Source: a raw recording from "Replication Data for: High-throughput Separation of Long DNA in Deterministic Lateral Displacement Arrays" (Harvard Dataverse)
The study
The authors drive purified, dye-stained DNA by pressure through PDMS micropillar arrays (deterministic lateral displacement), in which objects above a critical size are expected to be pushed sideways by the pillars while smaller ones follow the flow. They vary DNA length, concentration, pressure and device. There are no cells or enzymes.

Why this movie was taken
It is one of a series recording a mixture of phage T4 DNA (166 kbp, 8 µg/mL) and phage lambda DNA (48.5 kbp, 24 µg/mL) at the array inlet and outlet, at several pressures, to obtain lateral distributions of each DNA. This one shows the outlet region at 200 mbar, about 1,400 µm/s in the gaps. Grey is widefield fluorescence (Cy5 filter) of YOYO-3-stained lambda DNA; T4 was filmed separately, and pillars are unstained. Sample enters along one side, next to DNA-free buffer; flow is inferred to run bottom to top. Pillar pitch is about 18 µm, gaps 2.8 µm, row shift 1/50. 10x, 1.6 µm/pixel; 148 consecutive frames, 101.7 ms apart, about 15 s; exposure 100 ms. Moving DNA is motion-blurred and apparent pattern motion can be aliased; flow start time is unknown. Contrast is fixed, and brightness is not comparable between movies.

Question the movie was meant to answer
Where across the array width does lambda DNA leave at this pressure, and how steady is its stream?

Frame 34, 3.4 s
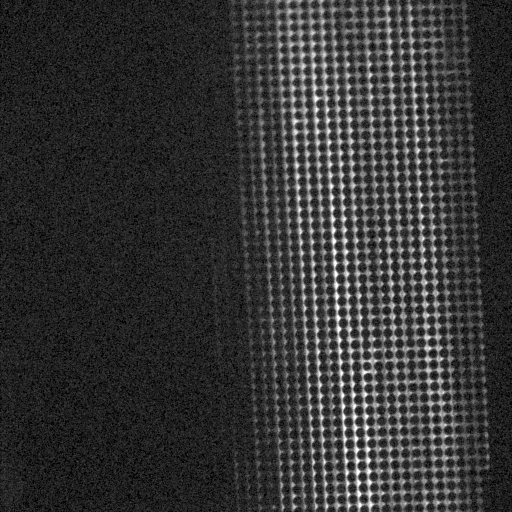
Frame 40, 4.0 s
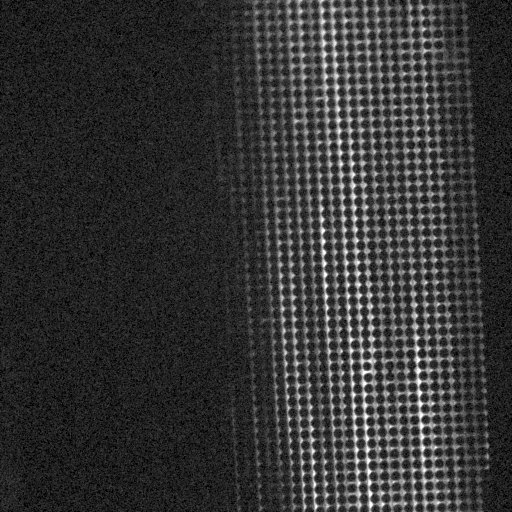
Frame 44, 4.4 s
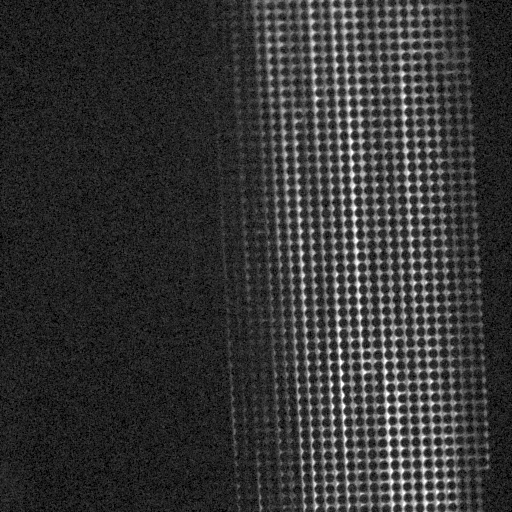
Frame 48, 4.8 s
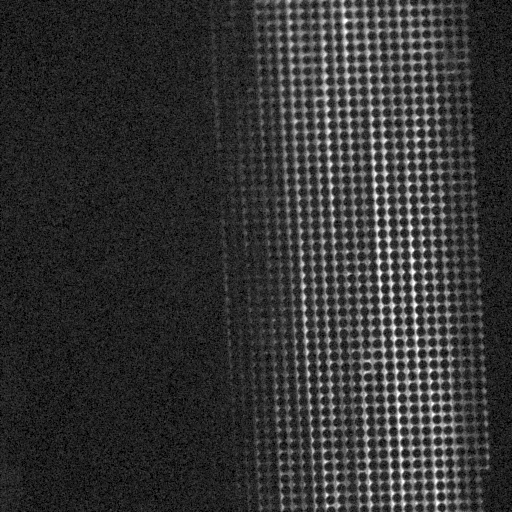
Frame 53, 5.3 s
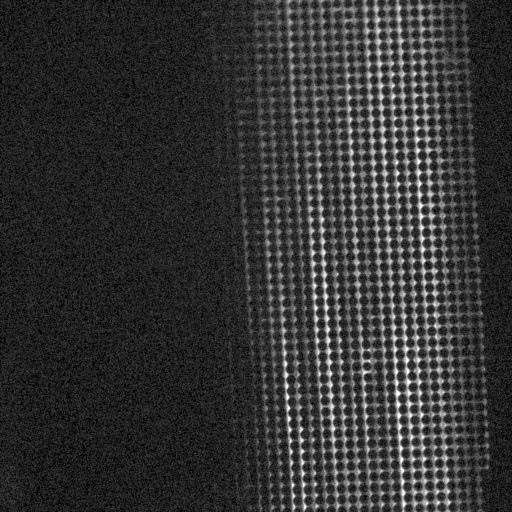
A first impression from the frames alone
Rich loads enter in successively more wallward columns, like a skewed front. Seen: the richest entry point steps toward the wall at about 0.2-0.3 s per column, while each load runs along its own column. Inference: a pulse fed evenly across the width would be skewed this way if wallward lanes are slower. A speed change of about 2% per column, roughly what 1,200 falling to 900 µm/s over fifteen columns gives, needs an upstream transit of roughly 10-15 s to make that delay. This is a testable number. If the device is much shorter, skew cannot be the whole cause, and a real sideways motion of the inlet stream or an oblique elastic concentration wave becomes more likely. Later offsets also go the other way (13.1 s), so the rule is not universal.

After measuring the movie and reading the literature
DNA-rich pulses lag column by column toward wall
At the two lower pressures, DNA-rich patches in the middle of a stream of lambda DNA tend to pass the exit of a pillar array later in each column nearer the sample-side wall (about a quarter of a second per column in this movie), probably because uneven flow slants the patches, but where that slant forms was not tested.

What is not known comes first. Why the lag arises is untested: no inlet movie, dye pulse or upstream speeds exist here, and one of two pressure comparisons went against simple flow shear.

What is seen: DNA-rich stretches run along pillar columns, and in the middle of the band they tend to pass later in columns nearer the sample-side wall. In this movie the next column lags in 9 of 11 mid-band pairs and is earlier in none; over all 18 pairs, 11 lag, 4 coincide and 2 lead. The typical delay is 2.34 frames (1.6-2.9), 0.24 s per column, similar in all four quarters. Mid-band was chosen after looking, but the result survives correction for that choice (p = 0.005) and holds without selection (p = 0.025). It is not special to the two moments the reader noted. Single bright peaks are nearly even (38 later, 31 earlier), and the two edges of the band show no resolved delay.

It repeats in 1 of 4 other movies, lambda DNA at 100 mbar: 11 of 18 pairs, 8 of 11 in mid-band, 0.61 s per column. It is absent in lambda at 1000 mbar and in T4 at both pressures.

Between 100 and 200 mbar the delay scales roughly with travel time, so the offset along the flow is similar, 282 and 236 um per column. That suits a passive front slanted by uneven flow. The reader's arithmetic also passes: the array is 22.9 mm long, so a speed change of about 1% per column would do.

Several measurements disagree. Mid-band speeds at the outlet change by only 0.40 +/- 0.32% per column, predicting 0.09 s. In the left flank, where the change is steepest, 0.64 s is predicted and 0.01 s found. At 1000 mbar a constant offset predicts +0.4 frame; I found -0.16, though an artificial 0.4-frame lag was recovered. At 100 mbar the delay may grow within the view faster than passive shear allows. The T4 lag toward the opposite wall, which I first took as support, is one load.

I still favour feed fluctuations slanted by wall-retarded flow, perhaps mainly in the inlet channels, at about 50%; the inlet part is inference. Matched shuffles, three filters and null results from the same analysis in three movies argue against an averaging artefact. The source passages read mention time-averaged profiles and pulsing concentrated T4, not this delay. The nearest paper opened links such streaks to sample fluctuations and focusing in inlet channels. What is left as new is a modest, measured column-to-column delay that outlet speeds do not explain.

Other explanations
1. Shear inside the array alone, from the speed gradient seen at the outlet (the reader's main idea). For: array long enough, overall sign right. Against: items (a) and (b) above; upstream speeds are unknown. About 15%.
2. Oblique viscoelastic wave. For: the same group reports waves in DNA in pillar arrays; the delay may grow within the view at 100 mbar. Against: absent at 1000 mbar, where waves should be stronger; the source's semidilute T4 stream was stable at 630 um/s (a different sample); loads are lane-bound. About 10%.
3. Displacement coupled to travel speed, with molecules leaking wallward into the next lane late. For: wallward bottom-to-top correlation 0.37 (lag 9.0 frames) against 0.29 on the other side and 6.1 frames in the same lane; could also explain growth within the view. Against: small asymmetry; not seen in T4. About 12%.
4. Sideways swing of the inlet stream. For: would move the richest lane; a swing slowing with flow would also scale. Against: a swing timed by the pump would keep a fixed time, but the delay changed 2.5-fold. No inlet film. About 8%.
5. Artefact of averaging, aliasing, flicker, tilt or lane choice. Against: matched shuffles corrected for lane choice, three filters, a second movie, and none in three movies analysed the same way. About 2%.
Remainder: none of these.

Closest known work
Nearest opened: PMC10893274 (passages). DNA in micropillar arrays; a caption attributes vertical stripes at lower flow velocity most likely to 'sample concentration fluctuations together with viscoelastic focusing occurring in the inlet channels'. Same: lane-bound streaks. Differs, and left as new: a measured column-to-column delay in a tilted (DLD) array, at two pressures, not matching outlet lane speeds.
PMC10603618 (passages): viscoelastic waves, including inlet-generated ones that dissipate downstream without lateral transport. Differs: triangular pillars, no skew in the passages read.
PMC9611613 (source, opened): pulsing T4 streams, no lane delay in the passages read.
PMC12177873 (passages): theory of pulses in slanted arrays where speed and angle both depend on particle size. Differs: particles, wall effects set aside.
PMC4751533 (abstract only, not opened): Taylor dispersion gives curved concentration surfaces in tubes.
Searches in checks returned no report of the same thing.

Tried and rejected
Pooling lags over 4 or more lanes: ambiguous peaks. Sign count of single bright peaks: 38 later, 31 earlier, near even. Growth of delay within the view: +0.85 frame at 200 mbar (CI -0.17 to 2.24), +1.26 at 100 mbar (CI 0.27-2.76). T4 lane speeds at 100 mbar too scattered to compare with lambda. T4 reverse lag near the opposite wall: dropped as support, a single load. My earlier excuse that blur hides the 1000 mbar delay: dropped after the added-lag control; that control did not model zero-lag light spill between lanes, which could pull a small lag toward zero. The first shuffle test used fewer rows in its null than in the data; replaced by a matched one.

